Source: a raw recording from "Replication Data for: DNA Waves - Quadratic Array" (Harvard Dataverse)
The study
Cell-free polymer physics. Solutions of purified, stained DNA are pushed by pressure through a microfluidic channel holding a square array of fixed micropillars. DNA length, concentration, buffer and pressure vary between recordings.

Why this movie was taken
It is one condition in that collection and was not chosen for what it shows; it may be uneventful. Phage lambda DNA (48.5 kbp), 400 ng/µL, in 5x TE with beta-mercaptoethanol (inferred 3%), at a nominal 1500 mbar; when pressure was switched on or off is unknown. Single grey panel, widefield fluorescence, 10x, mid-array (inferred from the file name). Grey is DNA-bound dye (YOYO-1 per the paper); brightness roughly follows local DNA amount and illumination. Pillars (pitch about 18 µm) and channel walls are dark; they are not cells. Single molecules are not resolved. About 1.60 µm per pixel (inferred), field about 819 µm. 225 consecutive raw frames, 21.0 ms apart, exposure 19 ms, 27.62 to 32.33 s into a 60 s recording. Flow direction is not recorded, and fluid can pass several pillars between frames. Contrast is fixed within this movie (gamma 0.8), not comparable with others.

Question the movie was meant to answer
How is DNA fluorescence distributed across the array at this pressure, and does the distribution change over time, where and how?

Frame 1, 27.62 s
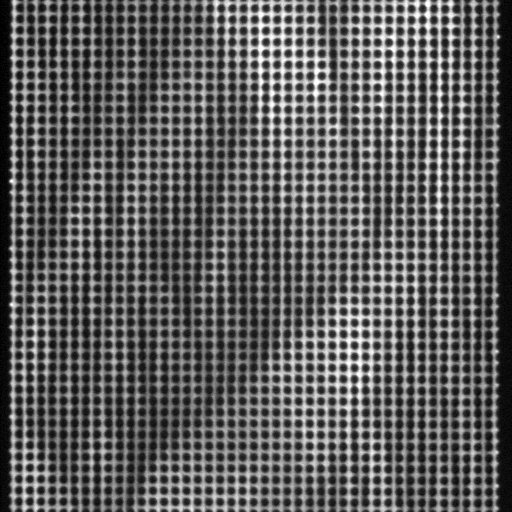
The system is a crowded solution of lambda DNA driven through a square forest of pillars. Each 48.5 kbp molecule is a flexible coil roughly a micrometre across at rest and, fully extended, about as long as the pillar spacing. At 400 ng/µL the coils should overlap well above the usual estimates for lambda, so neighbours probably entangle. Flow through the gaps stretches them, and they recoil when the strain eases; if stretching outpaces relaxation, the stored elastic stress can destabilise the flow even without inertia. In other work, DNA solutions in pillar arrays form concentration waves. The recording tests whether this DNA stays evenly spread at 1500 mbar.

It is already uneven. DNA-rich patches many pillars across lie beside poorer bands, with some boundaries slanting across the lanes and one fairly sharp in the close-up. In rich patches, DNA fills the gaps on all sides of the pillars, making a complete grid. In poorer bands it remains mainly in continuous parallel lanes, while spaces between successive pillars are dim. That suggests flow along the lanes, with depleted wakes behind pillars, though direction is unknown. Patch edges not matching the channel walls argue against uneven illumination alone. One frame cannot show whether the pattern travels or persists.

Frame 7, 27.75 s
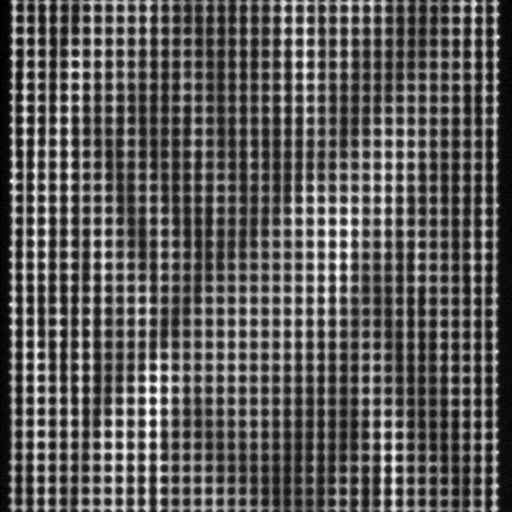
The DNA-rich patches are travelling along the lanes, which answers the question the first frame left open. The large patch with the oblique front moves steadily toward the upper end of the array in view, crossing about 11 or 12 pillar rows in 0.13 s, or roughly 1.6 mm/s. Lambda DNA diffuses less than a micrometre in that time, so flow must carry the pattern, or a wave must pass through the solution. The fluid's own speed and direction remain unmeasured.

The patch keeps its slanted, sharp leading edge but fades more gradually behind, where a depleted band follows. Another rich patch enters alongside it, extending the same oblique front. As the front passes, DNA fills the formerly dim spaces between successive pillars, so the lane-like and grid-like states belong to the moving pattern, not to fixed places in the array. In closely similar square arrays these spaces hold paired vortices that are poor in DNA, then accumulate and shed it, and wave peaks carry more extended, aligned DNA (PMC10893274). Probably the dim gaps here are such vortices being filled as the rich front arrives, but vortices and molecular conformation are not resolved.

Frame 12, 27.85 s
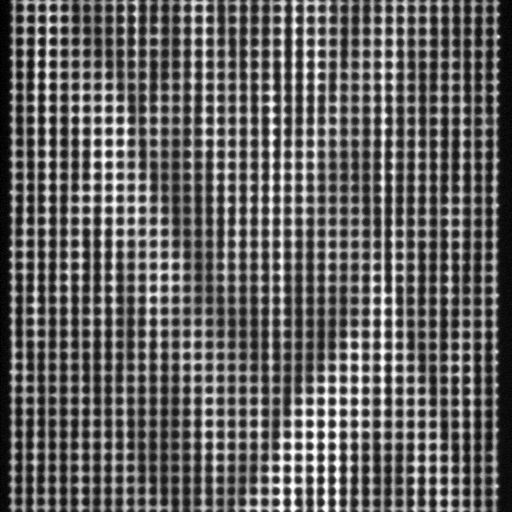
The travelling pattern is reshaping as it moves, so the DNA is not simply carried along in fixed clumps. The central rich patch advances only briefly, then breaks up within about 0.1 s into narrow bright lanes. On its left, DNA first surges ahead as a thin streak, then broadens into a grid-filled patch whose depleted border slants the opposite way. A very rich patch enters from below and joins the one on the right along a sharp oblique front. Rich flanks of opposite slant now enclose a V-shaped depleted wedge, threaded by lanes that still carry DNA.

Front speeds are roughly 1.5 to 2 mm/s but uneven between lanes, which suggests active redistribution, although unequal flow in neighbouring lanes could also shear the patches. If the fluid moves comparably, it passes a pillar about every 10 ms. The relaxation time measured elsewhere for lambda DNA at this concentration and buffer is 1.43 s (PMC10893274), more than a hundred times longer. Coils would then stay stretched from pillar to pillar, and the accumulating elastic stress probably drives this wave-like fluctuation, though stress itself is not visible.

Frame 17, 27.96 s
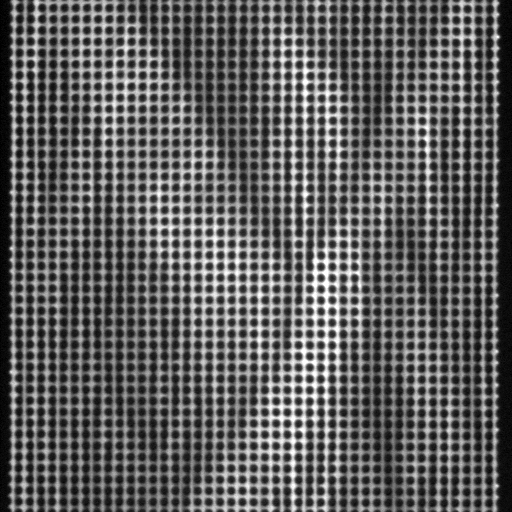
The DNA-rich flanks are converging, so the V-shaped depleted wedge closes from its apex and opens farther along the array. The apex retreats about 12 pillar rows toward the upper end in 0.1 s, roughly 2 mm/s, leaving only one or two dark lanes where the flanks meet. An oblique front advancing along the lanes would also appear to sweep sideways, so this alone does not prove that DNA crosses between lanes.

The densest patch behaves differently: its upper tip gains only about four rows, while its outer side depletes and it narrows into a steep column. Boundaries outrunning the rich core support reshaping rather than rigid transport. Inside the wedge, lanes that still carried DNA broaden into a second rich patch, splitting the depleted region into two smaller Vs.

The recurring V suggests neighbouring lanes are coupled, probably because entangled, stretched DNA transmits stress sideways through the gaps and diverts flow, but neither stress nor fluid velocity is measured here.

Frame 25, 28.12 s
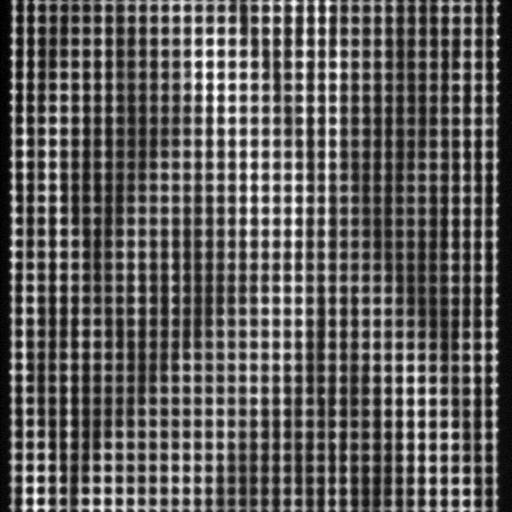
The DNA pattern is rearranging into a staggered array: depleted wedges now lie on both sides of a DNA-rich centre. The central wedge keeps closing, its apex retreating about 17 pillar rows toward the upper end in 0.16 s, still near 2 mm/s. Behind it, the two rich flanks merge into one broad, grid-filled column.

As that column passes, the lanes beside it deplete, and fresh rich patches entering near both walls close these side regions into Vs of their own. A dim zone is also opening in the centre behind the column, so the arrangement may be starting to repeat, though no full cycle is visible yet.

Enrichment is short-lived. The densest column on the right flank thins into bright lanes, while the left flank brightens into a compact patch. DNA is therefore redistributed within a travelling pattern whose front speed stays steady. Probably, elastic stress diverts flow around resistant, DNA-rich regions and feeds alternate sides, but the fluid velocity remains unmeasured.

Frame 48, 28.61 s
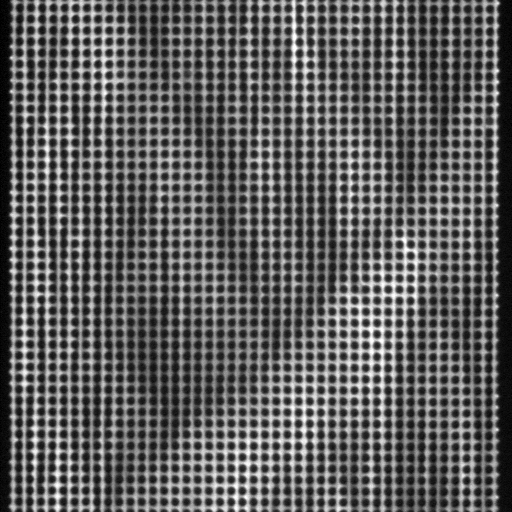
The DNA bands recur, but without settling into a regular cycle. The dim zone noted behind the central column widens by 28.29 s into a diamond-shaped depleted region framed by oblique DNA-rich bands. A new rich patch then forms near the centre, becomes compact by about 28.44 s, stretches into a narrow column, and is only a few bright lanes when it reaches the upper end. It survives roughly 0.2 s while travelling at about 1.4 to 2 mm/s, repeating the earlier gather-then-fray sequence.

The symmetry is now lost: one long rich band slants from the lower centre to the right flank behind a depleted V, while lanes near the left wall remain streaky. This front still advances near 1.8 mm/s, so propagation is steadier than arrangement. Repeated renewal argues against a one-off disturbance and fits a sustained elastic instability. DNA gathers and is drawn out again several times faster than the 1.43 s it would need to relax, so each new patch probably forms from coils still stretched by the last. Stress and fluid velocity remain unseen.

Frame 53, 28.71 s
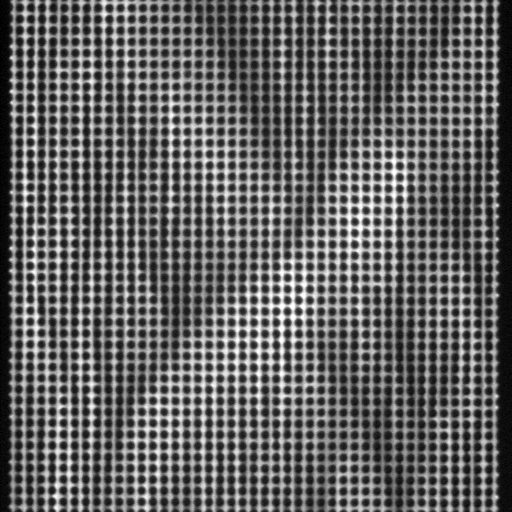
The long oblique DNA-rich band is breaking up as it travels. At 28.61 s it is nearly continuous from the lower centre to the right flank; by about 28.69 s it has separated into two compact, staggered patches with less-rich DNA between them. Both still fill the grid and keep the slanted front, which advances about 10 pillar rows in 0.10 s, or 1.8 mm/s. The band therefore splits without slowing.

Ahead, the DNA-poor V narrows to a few lanes as its left flank fills in. Behind the band, a depleted zone spreads obliquely down the right side, while lanes near the left wall stay streaky.

Splitting along the front suggests that the band is not one coherent unit: neighbouring groups of lanes probably gather DNA separately, coupled only loosely by entanglement. Uneven flow between lanes could also divide it, and these frames cannot distinguish the two.

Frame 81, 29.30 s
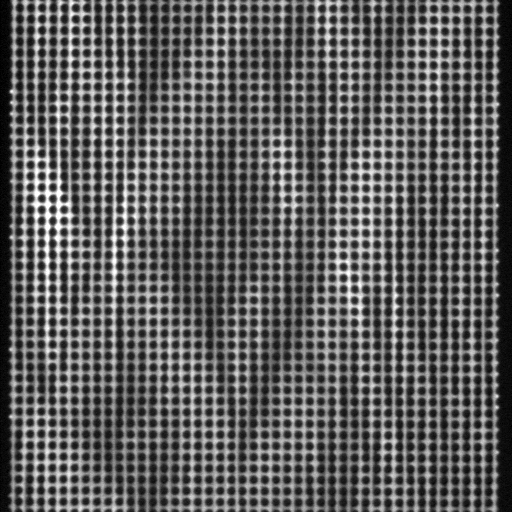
The DNA keeps switching between oblique bands and loose lanes, with no lasting arrangement. The split band travels on and thins; by 28.90 s, rich bands of opposite slant form a zigzag enclosing several depleted Vs, so the lost symmetry I noted was temporary. About 0.1 s later, much of the zigzag has frayed into bright lanes.

The DNA then reorganises on the left, where the formerly streaky lanes deplete into a broad V by 29.11 s. Its apex, and that of a smaller V on the right, run toward the upper end at roughly 2 mm/s as their rich flanks converge. A compact patch behind the left V stretches into an oblique band by 29.20 s and advances just as fast, near 2 mm/s, so depleted and enriched parts travel together. By 29.30 s, a depleted wedge occupies the centre and a dense patch lies near the left wall.

Gathering sites that keep shifting argue against a fixed pillar defect or uneven lighting. Probably, stretched, entangled coils repeatedly build up and release elastic stress, diverting flow into different lanes each time, but neither stress nor flow is measured.

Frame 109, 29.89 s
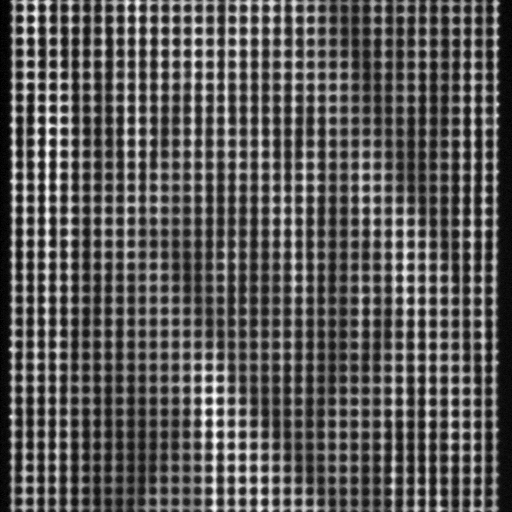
The DNA bands now switch slant while the pattern keeps travelling. By 29.49 s, two roughly parallel DNA-rich bands slope from the left side toward the lower centre. By 29.60 s, much of the DNA lies in loose lanes, apart from a compact column on the right and a weakening remnant of the left band. At 29.70 s, a long band of opposite slant has entered, and by 29.89 s the original slant returns in a right-hand band and a dense lower-central patch. Each reversal is a replacement by newly arriving bands, not one band rotating.

The opposite-slanting band splits by 29.79 s; one fragment advances about nine rows in 0.08 s, near 2 mm/s, then fades almost to the level of neighbouring lanes. The right-hand column also thins while advancing, at about 1.6 to 1.8 mm/s, so a patch can be drawn out without being left far behind.

Probably, the instability supports oblique waves of either slant, making Vs where they meet, as entangled DNA gathers and is drawn out. In square arrays of round pillars the two mirror-image slants are reported to occur about equally often (PMC10603618). Fluctuations arriving from upstream could also select the slant.

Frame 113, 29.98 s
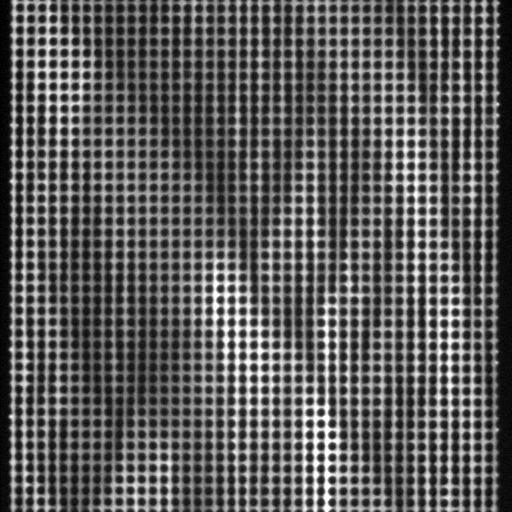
The DNA is consolidating into an echelon of similarly slanted rich bands, instead of switching slant again. The lower-central patch brightens and lengthens into an oblique, grid-filled band as its tip advances about nine pillar rows in 0.08 s, near 1.9 mm/s. The depleted zone behind it keeps pace, and fresh rich DNA enters below that zone.

Near the left wall, loose lanes gather into a compact patch whose tapering depleted band runs obliquely toward the centre; this patch advances only about five rows. The right-hand band draws out into a long column as the depleted V ahead of it closes. Another dense patch enters at the central band's trailing end, and short columns of opposite slant still divide the depleted gap.

Probably, entangled DNA gathers along these fronts faster than it is drawn out, with stress coupling lanes across each band. Similar slants could also reflect a shared upstream fluctuation; velocity and stress remain unmeasured.

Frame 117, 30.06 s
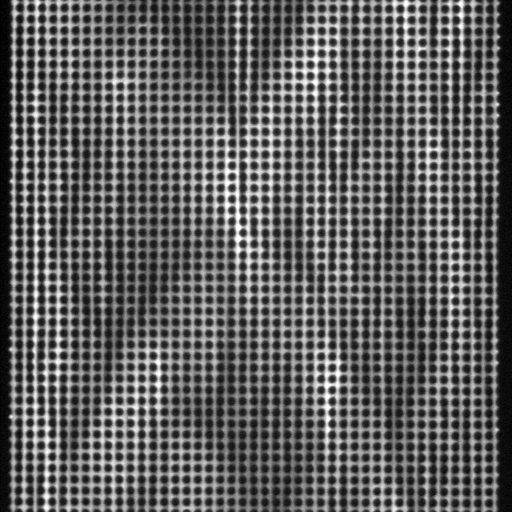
The echelon of DNA-rich bands comes apart within 0.08 s, so the consolidation I described was brief. The central band keeps travelling, its tip gaining about 10 or 11 pillar rows (roughly 2 mm/s), but its trailing end fades first and it shrinks to a column one or two lanes wide. The dense patch behind it also narrows and dims, advancing only about five rows, near 1.1 mm/s. The right-hand column frays into lanes.

DNA meanwhile gathers elsewhere. A patch in the lower left brightens and climbs about nine rows with the opposite slant, while DNA beside the left wall draws out into long bright lanes; a depleted wedge narrows between them. A new depleted zone opens in the lower centre, between the oppositely slanted patch and the fading column.

Unequal front speeds probably help pull the bands apart, as entangled coils are stretched along the lanes. Lateral diversion of DNA into newly enriched lanes is possible, but the newcomers could equally have arrived from upstream.

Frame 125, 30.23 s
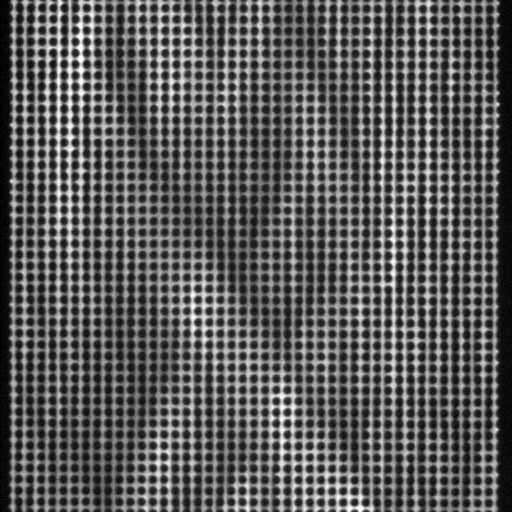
Drawn-out DNA lanes can regather as well as fray. The long bright lanes beside the left wall concentrate by 30.12 to 30.16 s into a compact, oblique patch that fills the grid across several lanes, then loosen again into long lanes by 30.23 s. This happens within view, so enrichment need not be imported ready-made from upstream, though supply along the lanes could still contribute.

The oppositely slanted patch in the lower left frays into lanes by 30.12 s. The lower-central depleted zone travels up the array and becomes a broad V. Behind it, DNA gathers into a staggered chain of two or three rich patches stepping toward the lower right, advancing near 1.5 to 1.7 mm/s. On the right, another dense patch rises and stretches into a narrow column.

Repeated gathering at different sites fits entangled coils locally impeding and diverting flow, then being drawn out again, but stress and fluid velocity remain unmeasured.

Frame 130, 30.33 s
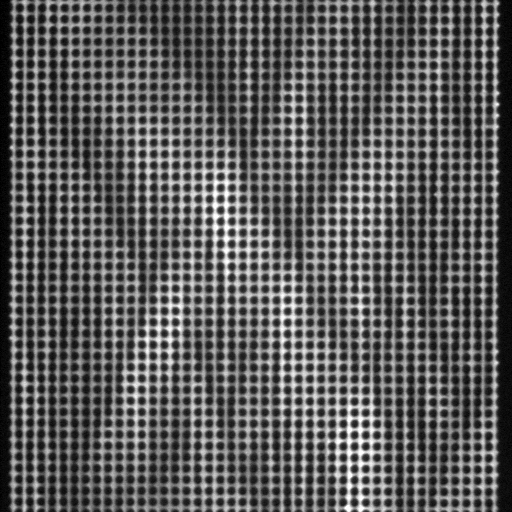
The DNA now holds an oblique arrangement for about 0.1 s while it travels, instead of fraying straight away. The staggered chain of rich patches climbs the array with its order intact, each patch gaining roughly 8 to 10 pillar rows (about 1.4 to 1.7 mm/s). A second, oppositely slanted band keeps pace on the left, nearly joining the chain in an inverted V. The leading patch broadens near 30.29 s, then narrows to a steep column; the rear patch becomes a dense block several lanes wide.

Ahead, a few bright lanes gather into a short column that splits the depleted V in two, and the long lanes on the right give way to a grid-filled oblique band. Between the inverted V's arms, DNA stays mostly in loose lanes.

Similar speeds along the chain probably let it persist, whereas unequal ones accompanied the earlier echelon's breakup. Crossing oblique waves, with elastic stress coupling the lanes, could produce this lattice, but so could shared upstream fluctuations.

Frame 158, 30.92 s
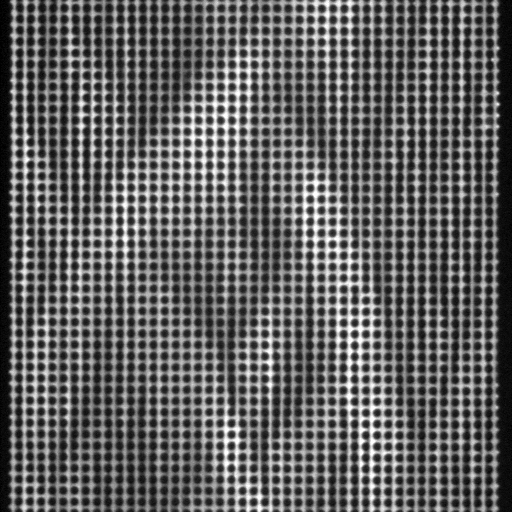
The DNA now sustains a band far longer than the roughly 0.2 s patches described earlier. The staggered chain first links into one oblique band by 30.44 s, then its upper part fades. A compact patch of opposite slant gathers in the lower centre by 30.52 s, and from 30.63 s a long band runs obliquely from there toward the right wall. This band nearly spans the array and stays recognisable to 30.92 s, advancing at about 1.6 to 1.9 mm/s while its right end dims. Behind it, a band of the first slant grows from a dense patch at a similar speed, re-forming an inverted V.

Matched speeds probably preserve this order, with entanglement coupling stress across lanes, though shared upstream fluctuations remain possible.

A bright speck, perhaps aggregated DNA, sits in the space between two successive pillars at 30.42 and 30.44 s. A similar speck then appears about 21 rows farther along the same pillar column at 30.50 s and curls in its new space at 30.52 s. If it is one object, it is held briefly in gaps, as a vortex there might do, and otherwise moves near 6 mm/s, so fluid outruns the bands and runs the same way. Its identity is uncertain.

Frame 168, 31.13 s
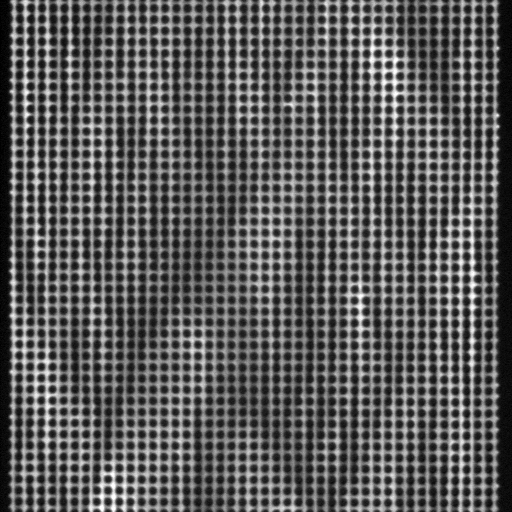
The DNA loses its inverted V and redistributes into a fainter, looser pattern. The long-lived left arm thins first, its trailing half sinking to neighbouring levels by 30.96 s as its tip nears the edge of view. The right arm climbs about five pillar rows by 30.98 s, near 1.5 mm/s, then frays into lanes by 31.03 s. Both arms were advancing at similar rates, so matched speeds alone do not preserve a band, contrary to my earlier suggestion.

Fraying is again not final: long bright lanes on the right give way by 31.13 s to a compact patch beside a small depleted V. On the left, a broad depleted V travels up more slowly, at about 1.2 to 1.6 mm/s, and becomes oblique, bordered by weak rich patches stepping toward the lower left, where a denser one enters.

The relative unevenness of the DNA falls by about a quarter by 31.09 s, to its lowest so far, then starts to rise. Probably, flow draws entangled coils out along the lanes, which stores elastic stress, and DNA gathers again where the stretched solution next resists flow. The lower contrast may be a lull, not decay of the instability.

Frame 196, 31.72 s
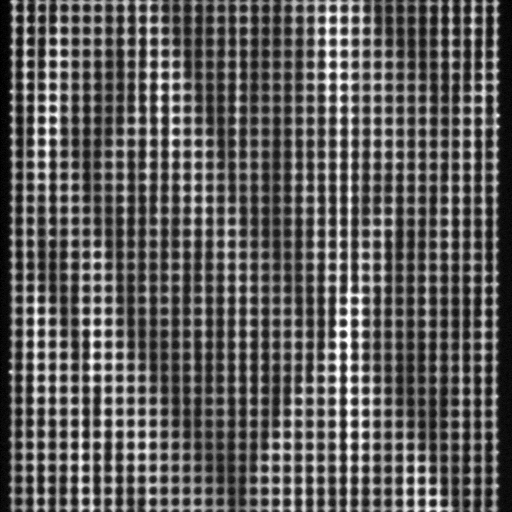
The DNA recovers its usual contrast quickly after the lull at 31.13 s, but fades once more before the interval ends. By 31.24 s the left V has sharpened between two dense flanks. By 31.32 s its apex has run up the array at about 2 mm/s, outpacing its rich right arm as the flanks converge; another V has formed behind it.

The DNA then merges into a broad central column, with bands of opposite slant stepping toward the lower right by 31.43 s. Much of it loosens into lanes, and near 31.6 s the unevenness drops almost as low as in the first lull. From 31.53 s, a column right of centre narrows, and a second dense patch follows in nearly the same lanes at about 1.5 mm/s. By 31.72 s contrast is high again, bright lanes link the two enrichments, and they border a large depleted V with slanted bands on its left.

Lulls therefore recur and reverse. Gathering sites do not always shift either: successive packets can share a path for about 0.2 s. Probably, entangled DNA stretched between them links the packets and keeps diverting flow there, though pulsed supply from upstream could also explain it.

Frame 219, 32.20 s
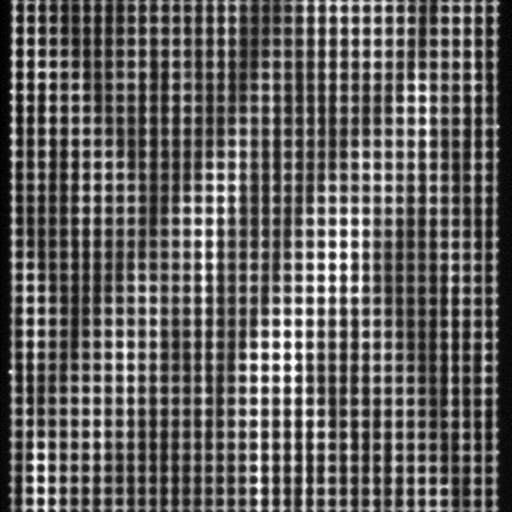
The DNA switches its dominant slant again: bands sloping one way pass out and a parallel set of the opposite slant replaces them. The lanes linking the two enrichments right of centre have lost that shape by 31.80 s, as the rear one joins a band stepping toward the lower right, so the shared path ended soon after I described it. The large V closes as its flanks converge, its apex running about 21 pillar rows by 31.95 s, slowly at first, then near 1.9 mm/s.

Behind its left flank a broad depleted zone opens by 31.89 s. From 32.04 s, bands of the new slant border that zone and climb together at about 1.3 to 1.6 mm/s, the right-hand one thickening into dense, grid-filled patches. This echelon lasts at least 0.16 s, outliving the one at 29.98 s.

Probably, stress coupled through entangled DNA keeps neighbouring bands aligned, but a fluctuation arriving from upstream could set the slant equally well.

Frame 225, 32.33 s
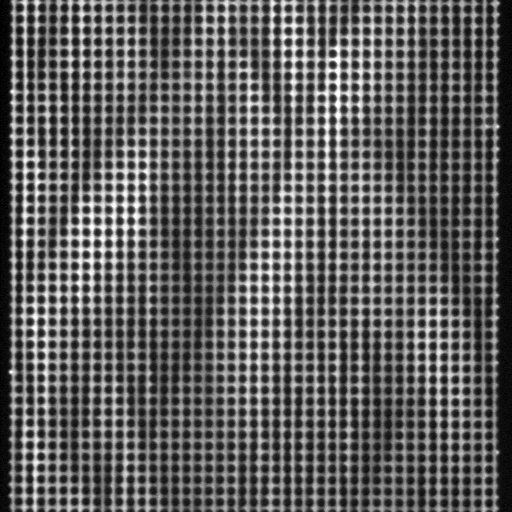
The DNA echelon loosens from the right while it re-forms on the left, so the pattern ends this 4.7 s sequence still renewing itself. The upper dense patch of the right-hand band runs about 14 pillar rows in 0.13 s, near 2 mm/s, and draws out from a grid-filled block to a column two or three lanes wide. The patch behind it fades to a moderate band, and the central band's bright core leaves view.

On the left, a weak band of the same slant concentrates into a compact patch by 32.31 s, with a depleted zone following the thinning central band beside it. Near the right wall, an oppositely slanted depleted border and rich patch restore a broad inverted V, so the new slant never took over the whole array.

Probably, entangled coils are stretched in one place as they gather in another, sustaining an elastic instability. Upstream fluctuations remain possible, since neither stress nor fluid velocity was measured.

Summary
Stained lambda DNA, probably entangled at 400 ng/µL, is driven through a pillar array, and its distribution stays uneven throughout. At 27.62 s, DNA-rich patches fill the gaps around pillars, while in poorer bands DNA is mainly confined to lanes. The pattern travels toward the upper end, mostly at 1.4 to 2 mm/s (typically 1.7) and sometimes near 1.2 mm/s, far too fast for diffusion. Patches gather, draw out into bright lanes, then may regather. Vs and a staggered arrangement form by 28.12 s, an echelon at 29.98 s breaks up by 30.06 s, and one long band lasts from 30.63 to 30.92 s. Contrast dips near 31.1 s and again near 31.6 s, recovering within about 0.15 s each time, and the dominant slant switches again by 32.20 s. Patches are still forming at 32.33 s. The relaxation time measured elsewhere for this DNA concentration and buffer is 1.43 s (PMC10893274), far longer than the passage from pillar to pillar, so coils probably stay stretched and elastic stress diverts flow and sustains the waves. Stress, conformation and fluid velocity were not measured.

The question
The movie answers the descriptive question clearly for this field and 4.7 s window. DNA fluorescence is uneven at the nominal 1500 mbar and changes continually, varying by about 18% at a given place. Rich oblique bands and depleted Vs span many pillars, travel along the lanes and rearrange within about 0.1 to 0.3 s. The frames at 27.62, 28.12, 29.98, 30.92 and 32.33 s show different arrangements; those between them show the travel. No site stays enriched, the pattern does not steadily decay, and there is no regular cycle, only a broad preference for fluctuations about 0.35 s apart. Companion recordings of the same solution support a pressure-driven effect: DNA varies by only about 3% in time at 300 mbar, forms weak, slow patches at 500 mbar, and shows a similar pattern moving near 2.5 mm/s at 2000 mbar. The cause is only partly answered: elastic instability fits, but pulsed supply from upstream is not excluded. The exact onset pressure and calibrated concentration cannot be judged here.

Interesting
1. DNA fills the spaces between successive pillars in rich patches but leaves them dim in poor bands. In similar square arrays these spaces hold vortex pairs that accumulate and shed DNA (PMC10893274), so each travelling front may be a synchronised filling and emptying of vortices. The pattern is clear, its cause uncertain. Sparsely labelled DNA plus tracer beads at higher magnification would show coil stretch and vortex flow.

2. Many patches gather and fray in about 0.2 s, several times faster than the measured 1.43 s relaxation, and fluctuations come faster at 2000 mbar with the same solution. Flow rate, or the time vortices take to fill and shed, may therefore set the rhythm more than relaxation does; confidence is moderate. Varying viscosity and DNA length at fixed flow speed would test this.

3. A bright speck rests in one gap at 30.42 and 30.44 s, and a similar one appears about 21 rows farther by 30.50 s. If it is one object, it moved near 6 mm/s, over three times faster than the bands. Bands could then be waves through which fluid passes, not carried clumps. Confidence is low, because its identity is unproven. Beads tracked at higher frame rate, alongside DNA imaging, would compare fluid and band speeds.

